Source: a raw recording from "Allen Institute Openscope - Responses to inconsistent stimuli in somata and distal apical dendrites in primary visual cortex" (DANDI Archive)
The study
Head-fixed mice on a running disc were habituated over days to visual sequences with consistent features. Inconsistent events were then introduced during two-photon imaging of primary visual cortex, in cell bodies or distal apical dendrites of layer 2/3 or layer 5 pyramidal neurons. It asks how these compartments respond to pattern-violating stimuli and whether this changes with experience.

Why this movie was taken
It is one clip of many, not chosen for its content, and may be uneventful. Awake male mouse 412933 (Cux2-CreERT2;Camk2a-tTA;Ai93, 99 days old), session 6 of 6 deposited. Plane: layer 2/3 distal apical dendrites, 50 µm deep; a few cell bodies may also lie in it. GCaMP6f brightens when calcium rises. Left: fluorescence, fixed contrast. Right: same field, dF/F against each pixel's median in this clip, black 0% to white +46%, dim pixels damped; decreases are not shown. Squares flow leftward (temporal to nasal) at 50 degrees/s throughout; 25% reverse direction from 17.1 to 19.1 s. Mean running speed is about 0 until the last 2 s (1 cm/s). 160 frames over 47.58 s, about 0.3 s each; nine raw frames averaged per frame, so fast events are blurred. Motion-corrected by the authors, cropped, resized, smoothed; 1.04 µm per pixel; orientation may be rotated or mirrored.

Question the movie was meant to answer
Does calcium in these dendrites change during the clip, where and when, and is any change related to the inconsistent flow?

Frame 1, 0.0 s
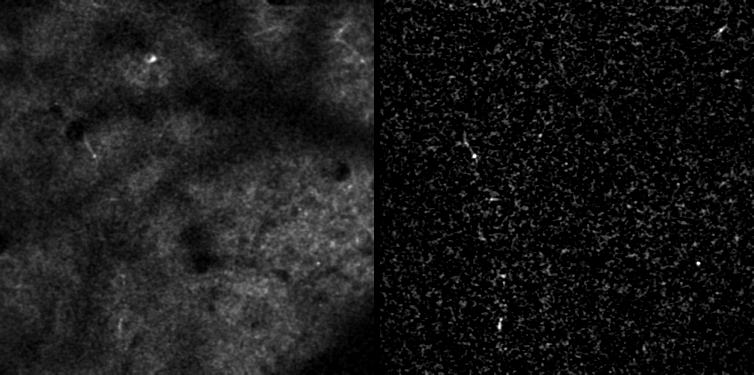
These are distal apical dendrites of layer 2/3 pyramidal neurons, imaged in layer 1 of mouse visual cortex, with GCaMP6f reporting their calcium. Their cell bodies mostly lie deeper, so each neuron appears as short, thin pieces where a branch crosses the plane, set in a haze of unresolved fine processes. Dark bands and round gaps are probably blood vessels, which lack indicator and shade the tissue below. In other work, layer 1 dendrites receive much long-range feedback, and their calcium rises through synaptic NMDA receptors, voltage-gated channels opened by local dendritic spikes, or back-propagating action potentials. The experiment asks whether flow that violates a learned pattern changes this activity; here a quarter of the squares will reverse at 17.1 s.

With consistent flow and the mouse still, activity is sparse. One dendritic segment beside a round vessel gap is above its clip median, brightest at a punctum on its end, possibly a spine or a steeply angled branch. Short segments farther along a rough line are also raised, perhaps one dendrite weaving through the plane, as are a process at a far corner and an isolated punctum. The brightest spot in raw fluorescence shows no clear rise, so its brightness is mostly baseline. The surrounding neuropil shows only noise-like speckle.

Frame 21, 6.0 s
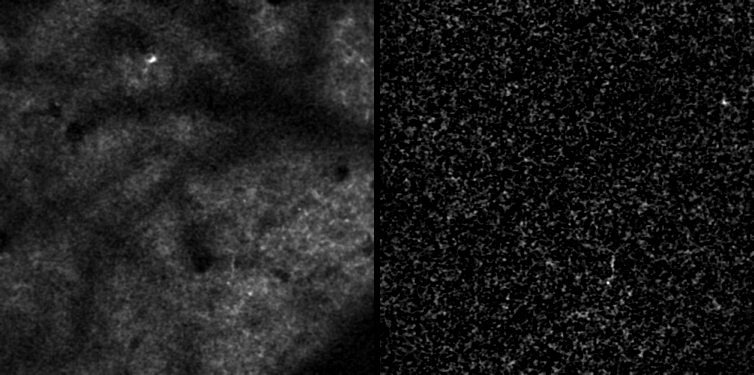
Calcium in these dendrites rises in brief, scattered events that pass from one branch to another, with no field-wide response to the consistent flow. The segment beside the vessel gap and those along the rough line drop out by 0.3 s, stand out together again at 0.9 s, and the segment beside the gap returns at 2.4–2.7 s. Joint rises at fixed sites make one dendrite or neuron likely, though they don't prove it. The fades probably reflect calcium being pumped out and buffered, plus GCaMP6f's own off-rate; its half-decay in mouse visual cortex averages about 0.14–0.35 s (PMC4177405), so a weak event can vanish between frames.

Other branches take turns: a process at the field edge at 0.9 s, a small fork near another edge at 1.2 s and weakly at 3.9–4.5 s, a dendrite hugging the small round gap in the dense neuropil at 1.5 s, and a segment roughly 30 µm long bordering the large vessel shadow at 1.8–2.1 s, gone by 2.4 s. A rise along that whole segment suggests a regenerative dendritic event or a back-propagating spike more than input to a single spine. The field was nearly silent at 5.1 s; now a short segment and a separate punctum are weakly raised. With flow constant and the mouse still, this sets the spontaneous baseline against which the reversal must be judged.

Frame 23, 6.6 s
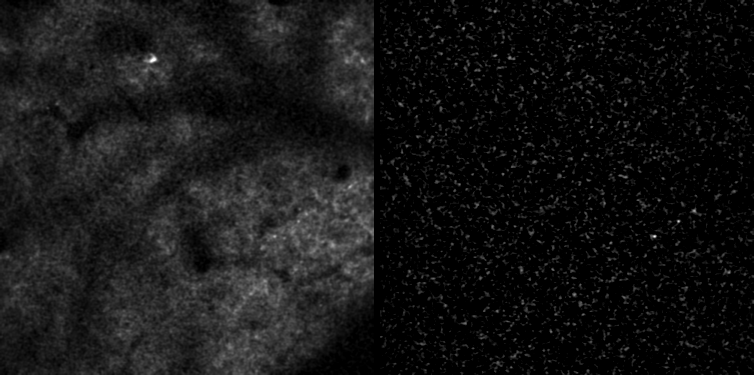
Calcium activity moves to another small set of sites while the flow and the still mouse stay unchanged, so this is still spontaneous baseline. The short segment and separate punctum that were weakly raised at 6.0 s are back in the noise by 6.3 s. By then two puncta about 30 µm apart have risen in the densely labelled neuropil, and both persist, somewhat dimmer, at 6.6 s. Rising and fading together suggests one source, perhaps a single dendrite crossing the plane at two points, or two branches of one neuron sharing a back-propagating or dendritic spike. A faint third spot at 6.6 s is barely above noise. Separate synaptic inputs to two spines remain possible.

The neuropil also dims by roughly a tenth across the field between 6.0 and 6.6 s. Vessel gaps and other fixed structures keep their shape, so a small drop in background calcium explains this better than a change of focus.

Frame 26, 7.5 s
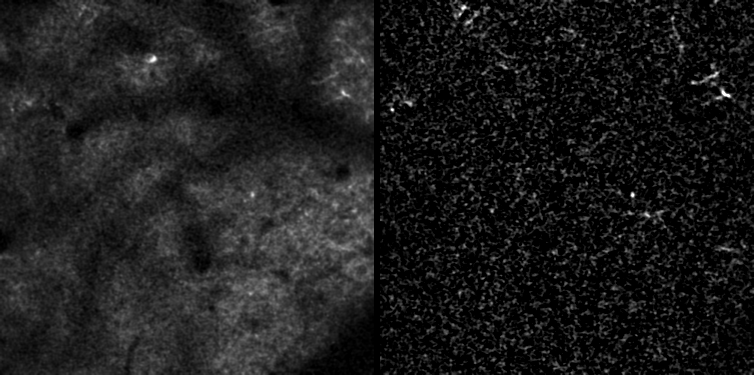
Several sets of dendrites become active in quick succession while the flow is consistent and the mouse still, each set at its own sites. At 6.9 s a branched cluster beside the elongated vessel gap, a beaded process well over 100 µm long and a short segment in the dense neuropil appear together. By 7.2 s they are gone, and a forked dendrite near the field edge, two segments about 160 µm from it at the edge of the dense neuropil, and the segment beside the round vessel gap are raised instead. The fork and the two segments also rose together at 1.2 s, so they probably belong to one neuron or share input. By 7.5 s the fork keeps its junction but has lost an arm, a neighbouring process has appeared, and a punctum and a short piece beside it stand out in the neuropil.

Such turnover is fast, but brief GCaMP6f signals can fall below noise within 0.3 s. Tissue movement is a weaker explanation: the vessel gaps and a capillary-like dark curve low in the field keep their form, and no dendrites dim as others brighten, as a shift of plane should cause. A very small shift can't be excluded.

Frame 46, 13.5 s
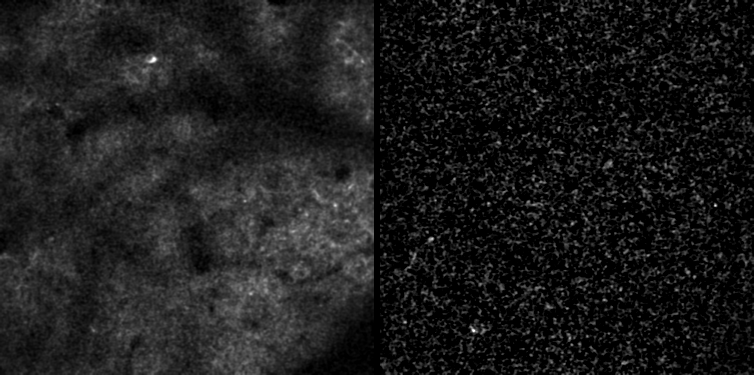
Dendritic calcium alternates between brief multi-branch events and near silence, with flow still consistent and the mouse still. The forked dendrite fades by 7.8–8.4 s, as expected from calcium clearance. At 8.1 s a row of puncta spanning roughly 100 µm on either side of the large vessel shadow is raised; pieces on the same line return faintly at 9.6 s and as two puncta at 10.5 s. These are probably spines or crossings of one process.

The clearest repeated event involves a curved process at the field edge, a wavy segment about 40 µm long in the dense neuropil and two puncta near that edge. They rise together at 9.3 s, are back in the noise by 9.9 s, and rise more strongly at 10.8 s before vanishing by 11.1 s. The pieces lie up to about 180 µm apart, so a back-propagating spike or tuft-wide event in one neuron would explain them better than input to a single branch. At 11.7 s a different, fine branched set crosses the neuropil for one frame.

The field then quietens. One punctum in the dense neuropil holds its position from 12.6 to 13.5 s while dimming, and a new pair appears on the opposite side at 13.5 s.

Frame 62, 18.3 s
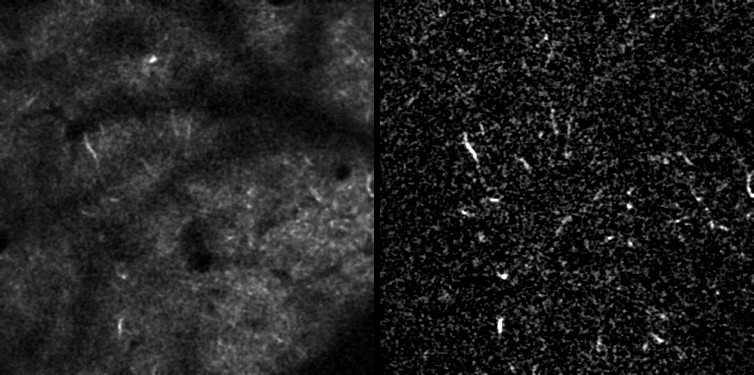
About 1.2 s into the flow reversal, many dendritic segments across the field rise together, the broadest calcium event so far. The new pair of puncta brightened at 13.8 s and faded. At 15.9 s the curved edge process and the puncta near it rose once more, and they were gone by 16.2 s, leaving near silence at 17.1 s. Activity then built during the reversal: about a dozen sites at 17.4 s, a short forked piece near the dense neuropil at 17.7 s, roughly 28 sites at 18.0 s and about 50 now. The brightest, a segment about 35 µm long, is the one beside the round vessel gap that was raised at 0.0 s, and the pieces along its rough line rise with it. Near-parallel processes below the large vessel shadow, a beaded chain in the dense neuropil and a curved process at the edge join in.

The vessel gaps and the steady bright spot are unchanged and nothing dims, so calcium entry in several neurons is much likelier than movement. The mouse is not running and its pupil barely changes (0.38 to 0.40 mm), which gives no sign of an arousal surge. Shared feedback about the violated pattern is a plausible driver, but one trial can't establish it, and smaller multi-branch events occurred without a reversal.

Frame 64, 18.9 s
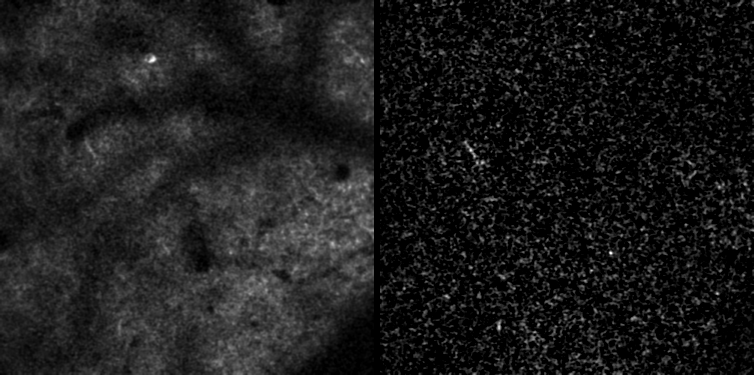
The dendrites return almost to baseline while the flow is still reversed, so whatever raised them at 18.3 s was brief rather than sustained through the inconsistent event. Branches fade at different rates. The curved edge process and many puncta in the dense neuropil are gone or much weaker by 18.6 s. The segment beside the round vessel gap and the pieces along its rough line, nearly 190 µm from end to end, stay bright at 18.6 s and then fall in parallel to about a third of their peak by 18.9 s.

That graded fade in place fits calcium extrusion plus GCaMP6f unbinding. Because these pieces also rose together at 0.0 and 0.9 s, they probably belong to one neuron whose tuft shared the event. In other work, layer 5 tuft calcium events in visual cortex are mostly shared across branches (PMC6974354); layer 2/3 neurons can differ, since back-propagating spikes evoke calcium entry in some dendrites but not their sister branches (PMC8979587). The pieces that faded sooner may belong to other neurons with weaker or earlier events. One reversal cannot establish a link to the stimulus.

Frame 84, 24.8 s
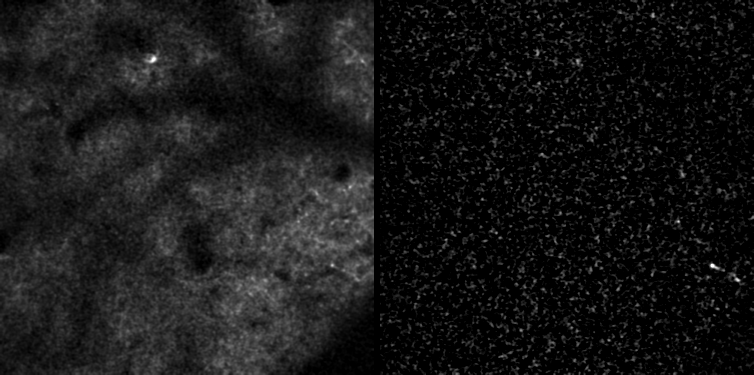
The dendrites return to scattered activity after consistent flow resumes at 19.1 s, with one further multi-branch event. At 19.5–19.8 s calcium is strongly raised along about 35 µm of a dendrite just below the large vessel shadow, the segment active at 1.8–2.1 s, together with a punctum nearly 150 µm away across the shadow. Both return weakly at 21.8 s, so this is a second activation of one neuron or of a pair sharing input. At 20.9–21.2 s the fork near the edge and the two segments about 160 µm from it rise together as they did at 7.2 s, with the curved edge process joining at 20.9 s.

Single branches follow: a far-corner process at 21.8 s, the dendrite hugging the small round gap in the dense neuropil at 22.4–22.7 s, a curved edge process at 21.8 s and again at 23.9–24.5 s, and the segment beside the round vessel gap at 24.2–24.5 s. Whole-segment rises again fit local dendritic or back-propagating spikes. The diffuse neuropil signal is brightest so far at 20.3–20.6 s and falls by about a tenth by 21.2 s. Now only two puncta about 30 µm apart stand out, fading from 24.5 s, probably on one thin process. Events this strong after the reversal weaken a specific link to inconsistent flow, although a delayed response remains possible.

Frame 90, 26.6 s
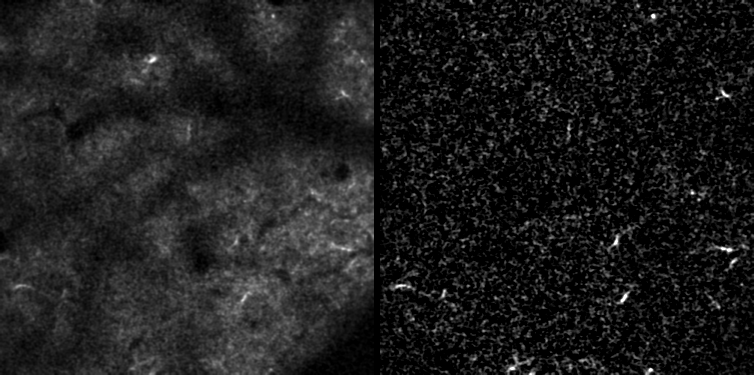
Many dendritic segments stand out together at 26.6 s, about 7.5 s after consistent flow resumed and with the mouse still, so a multi-branch event does not need a reversal, though this one involves fewer than half as many sites as at 18.3 s. The two puncta were already gone by 25.1 s, leaving the field almost silent. One process low in the field then rose at 25.4 s and was brighter and longer at 25.7 s, a build-up that fits a real dendritic calcium event. It was lost at 26.0 s and faint again at 26.3 s.

The fork near the edge and the two segments at the edge of the dense neuropil then appeared together again, as at 7.2 and 20.9 s, with the segment just below the large vessel shadow faintly raised. Two further segments in the neuropil and a curved process on the far side rose in the same frame. The return of familiar groups points to several neurons activating at once, perhaps through shared input or the slightly higher arousal suggested by a pupil of 0.45 mm against 0.38 mm before the reversal. Vessel gaps stay as sharp as before and nothing dims clearly, so movement of the plane is a weak explanation.

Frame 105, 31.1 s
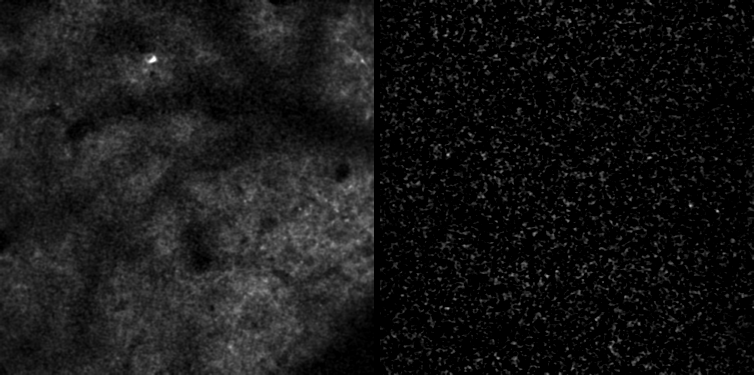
Dendritic calcium falls from the broad rise at 26.6 s and then pulses again in familiar groups before near silence, all under consistent flow with the mouse still. The fork and the neuropil-edge segments weaken by 27.2 s and are raised again at 27.5 s, while the segment just below the large vessel shadow goes from faint to bright with its distant punctum.

After a quiet field at 28.1 s, the curved edge process, the wavy segment about 40 µm long and the puncta in the dense neuropil are raised at 28.7 s, the same set as at 9.3 and 10.8 s. They nearly drop out at 29.0 s, rise again in place at 29.3 s and are dimmer at 29.6 s. At 30.2 s this set, the fork and the shadow segment are all raised in one frame, and by 30.5 s nearly everything is gone. Repeated pulses in the same pieces, up to about 180 µm apart and with vessel gaps unchanged, fit bursts of spikes or tuft-wide events in a few neurons, each cleared within a frame or two. The puncta may be spines or branches crossing steeply. Such spontaneous clusters further weaken any specific link to the reversal.

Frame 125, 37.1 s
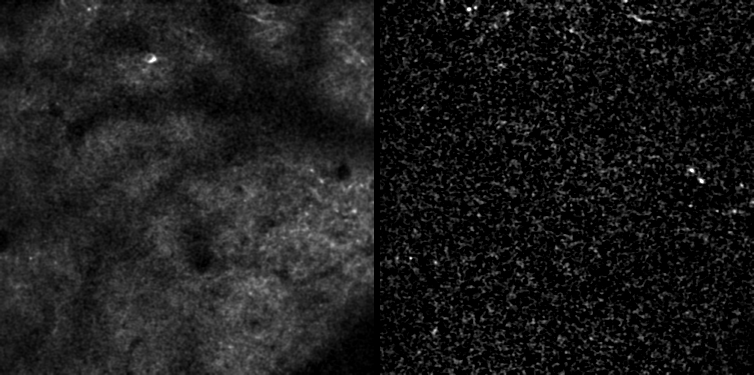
Dendritic calcium stays sparse and keeps passing between branches, with consistent flow and the mouse still, 12 s or more after the reversal ended. The branch just below the large vessel shadow is strongly raised at 31.4–31.7 s and fading at 32.0 s, then strongly raised along 30–40 µm again at 33.8–34.1 s and gone by 35.0 s. Its distant punctum follows both times. Two full events separated by more than a second of baseline fit repeated dendritic or back-propagating spikes in one neuron. An edge process in the dense neuropil is raised at 32.0 s and again at 32.9–33.2 s.

At 35.0 s the curved dendrite hugging the small round gap, a cluster in the dense neuropil and an oblique piece rise together, then fade within a frame or two, as expected from calcium clearance. After near silence at 36.2 s, two puncta about 15 µm apart are raised near that gap, perhaps on one thin dendrite, while other processes and puncta appear at the far edge. This ongoing turnover needs no reversal.

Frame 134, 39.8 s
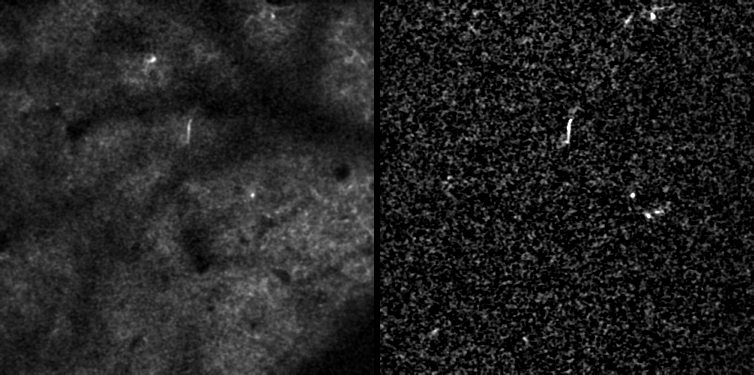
Several neurons activate together at 37.4–37.7 s, the second broadest event so far, more than 18 s after the reversal ended and with the mouse still. At 37.4 s the segment just below the large vessel shadow rises along with the curved edge process, the wavy segment and their puncta. At 37.7 s the shadow segment is brighter, and the fork and several corner processes have joined, giving about 32 raised sites. Most fade by 38.0 s. The shadow segment is at baseline from 38.3 to 39.5 s and strongly raised in the same place at 39.8 s, again with its distant punctum, so it has activated twice; repeated dendritic or back-propagating spikes would do this.

The curved dendrite hugging the small round gap gives a clean single event: raised at 38.0 s, weaker in place at 38.3 s and gone by 38.6 s, as expected from calcium clearance. At 39.2–39.5 s the fork and processes near one corner are raised. A punctum in the neuropil builds from 39.5 to 39.8 s with short pieces beside it, the same group as at 7.5 s and probably parts of one dendrite. Vessel gaps stay sharp throughout, so movement is not needed to explain this spontaneous activity.

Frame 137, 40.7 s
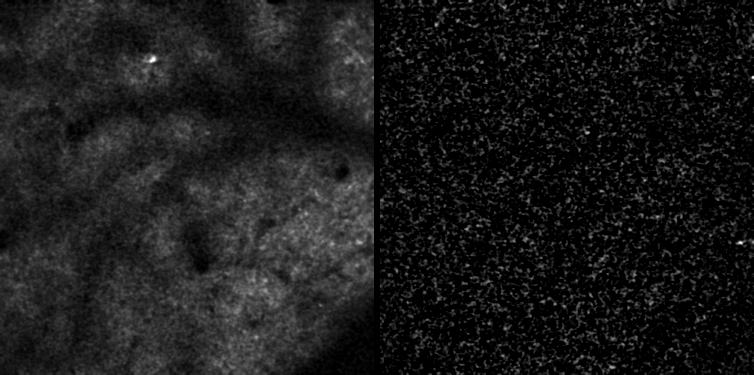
The dendrites fall almost silent within a frame or two, a spontaneous lull under unchanged flow with the mouse still. By 40.1 s the segment below the large vessel shadow has dropped close to baseline, but its distant punctum remains weakly raised to 40.4 s, and the short pieces in the neuropil and a process low in the field leave faint traces at 40.1 s. Those traces in place fit calcium clearance and GCaMP6f decay, which can remove most of a brief signal in 0.3 s, and the vessel gaps stay sharp.

Only weak, brief candidates follow: a short process at one edge at 40.4 s, then two small spots at the opposite edge at 40.7 s. The neuropil also dims by about a tenth between 39.8 and 40.7 s, so diffuse calcium is probably falling along with the branch events.

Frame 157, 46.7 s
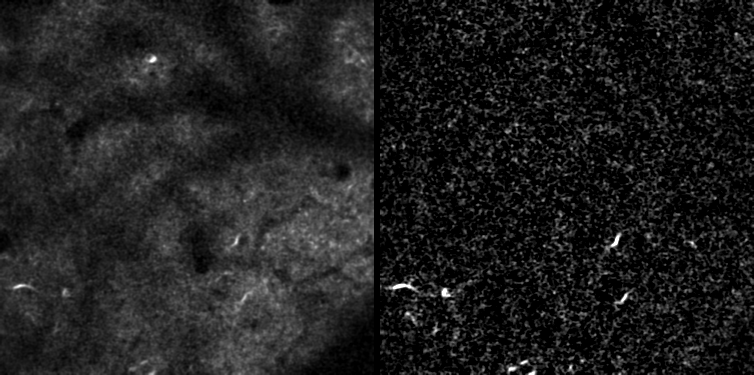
The lull ends in two bursts of dendritic calcium, and the first comes before the recorded slow run, so running did not start the activity. The field is nearly silent from 41.0 to 43.1 s. The curved edge process and its two puncta then rise at 43.4 s, the segment below the large vessel shadow at 44.3 s, and one short process in the dense neuropil alone at 44.6 s. From 44.9 to 45.5 s the fork, the neuropil-edge segments, the two puncta near the small round gap and then the shadow segment are raised, much the same set as at 37.7 s. Processes near two opposite edges follow at 45.8 s, and 46.1 s is silent.

Speed averages 1 cm/s only after 46 s, when the pupil also widens to 0.49 mm. A different set builds in place from 46.4 to 46.7 s: a curved segment roughly 30 µm long, a punctum about 45 µm away and two segments near the elongated vessel gap over 200 µm from it. These also rose together at 26.6 s. The two-frame build-up and unchanged vessel gaps favour real calcium over a shift at run onset. In other work, running raises calcium in visual cortex tufts (PMC6974354), so arousal could contribute here, but the same set was active earlier without it.

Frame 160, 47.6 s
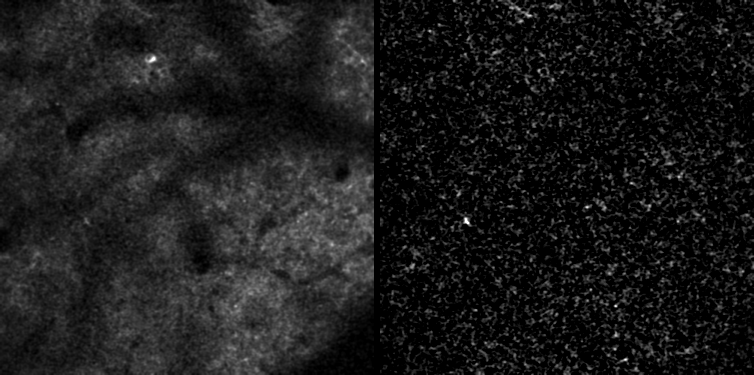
The dendrites fall back to near silence as the clip ends, so the burst at 46.7 s was brief and did not last through the slow run. The curved segment, its partner punctum and the two segments near the elongated vessel gap all drop by 47.0 s, leaving faint traces in place, and are nearly lost by 47.3 s. That stepwise fade fits calcium clearance and GCaMP6f decay, and the vessel gaps keep their form. At 47.6 s only an isolated punctum and faint oblique processes at the edge are raised.

Across the clip, calcium changes in brief events that keep returning to the same groups of dendritic pieces, each probably one neuron or a few sharing input, with occasional frames in which several groups coincide. The broadest coincidence, about 50 sites, fell within the reversal, but smaller ones of about 20–30 sites came without it. This single trial is therefore suggestive and shows no proven link to inconsistent flow.

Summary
Distal apical dendrites of layer 2/3 pyramidal neurons receive feedback and local input in layer 1. GCaMP6f reports calcium entering through synaptic receptors and voltage-gated channels. Here that calcium changed in brief events, mostly one to three frames long, that kept returning to the same groups of dendritic pieces. A segment beside a round vessel gap and pieces along a rough line rose together at 0.0, 0.9 and 18.3 s. A fork and two segments about 160 µm from it rose together at 1.2, 7.2, 20.9, 26.6 and 37.7 s, and a curved edge process, a wavy segment and two puncta at 9.3, 10.8, 28.7 and 37.4 s. Each group is probably one neuron, or a few sharing input. About 50 sites were raised at 18.3 s, 1.2 s into the reversal, but activity was almost back to baseline by 18.9 s with the flow still reversed. Smaller coincidences followed at 20.9, 26.6, 37.7, 45.5 and 46.7 s; only the last overlapped slow running. Vessel gaps kept their form and dendrites did not dim as others brightened, so tissue movement explains little of this.

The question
Partly. Calcium does change, at scattered sites throughout the clip: beside the vessel gaps, just below the large vessel shadow, near the edges and in the dense neuropil. The link to inconsistent flow is suggestive but not resolved. Activity built from near silence at 17.1 s through 17.4–18.0 s to the broadest event of the clip at 18.3 s, without running or a clear pupil change. However, it was not sustained, and events with up to about 32 sites (37.7 s) occurred without a reversal. One reversal can neither establish nor exclude a response.

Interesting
First, a segment about 35 µm long just below the large vessel shadow and a punctum nearly 150 µm away rose together about twelve times, only once before the reversal (1.8–2.1 s) and the rest after 19.5 s, including 33.8, 37.7, 39.8 and 45.5 s. They are probably one neuron sharing back-propagating or tuft-wide spikes. Confidence is high for repeated calcium events, moderate for one neuron, and low for any effect of the reversal, because the pupil was also slightly wider later. Somatic recording, tracing in a volume stack and many trials would test it.

Second, puncta rose in close pairs: about 30 µm apart at 6.3–6.6 s and 24.5–24.8 s, and about 15 µm apart at 37.1–37.4 s and again at 44.9–45.5 s. Each pair may be spines or crossings of one dendrite sharing an event. Confidence is moderate for the repeating pair, low to moderate for the others. Correlating them over the full session would tell.

Third, the brightest raw spot persists with little relative rise, although its raw brightness is at the display ceiling, so small changes there are hidden. It could be a steeply crossing process with high baseline, or an autofluorescent deposit. Confidence is low. Spectral imaging and a depth stack would separate these.

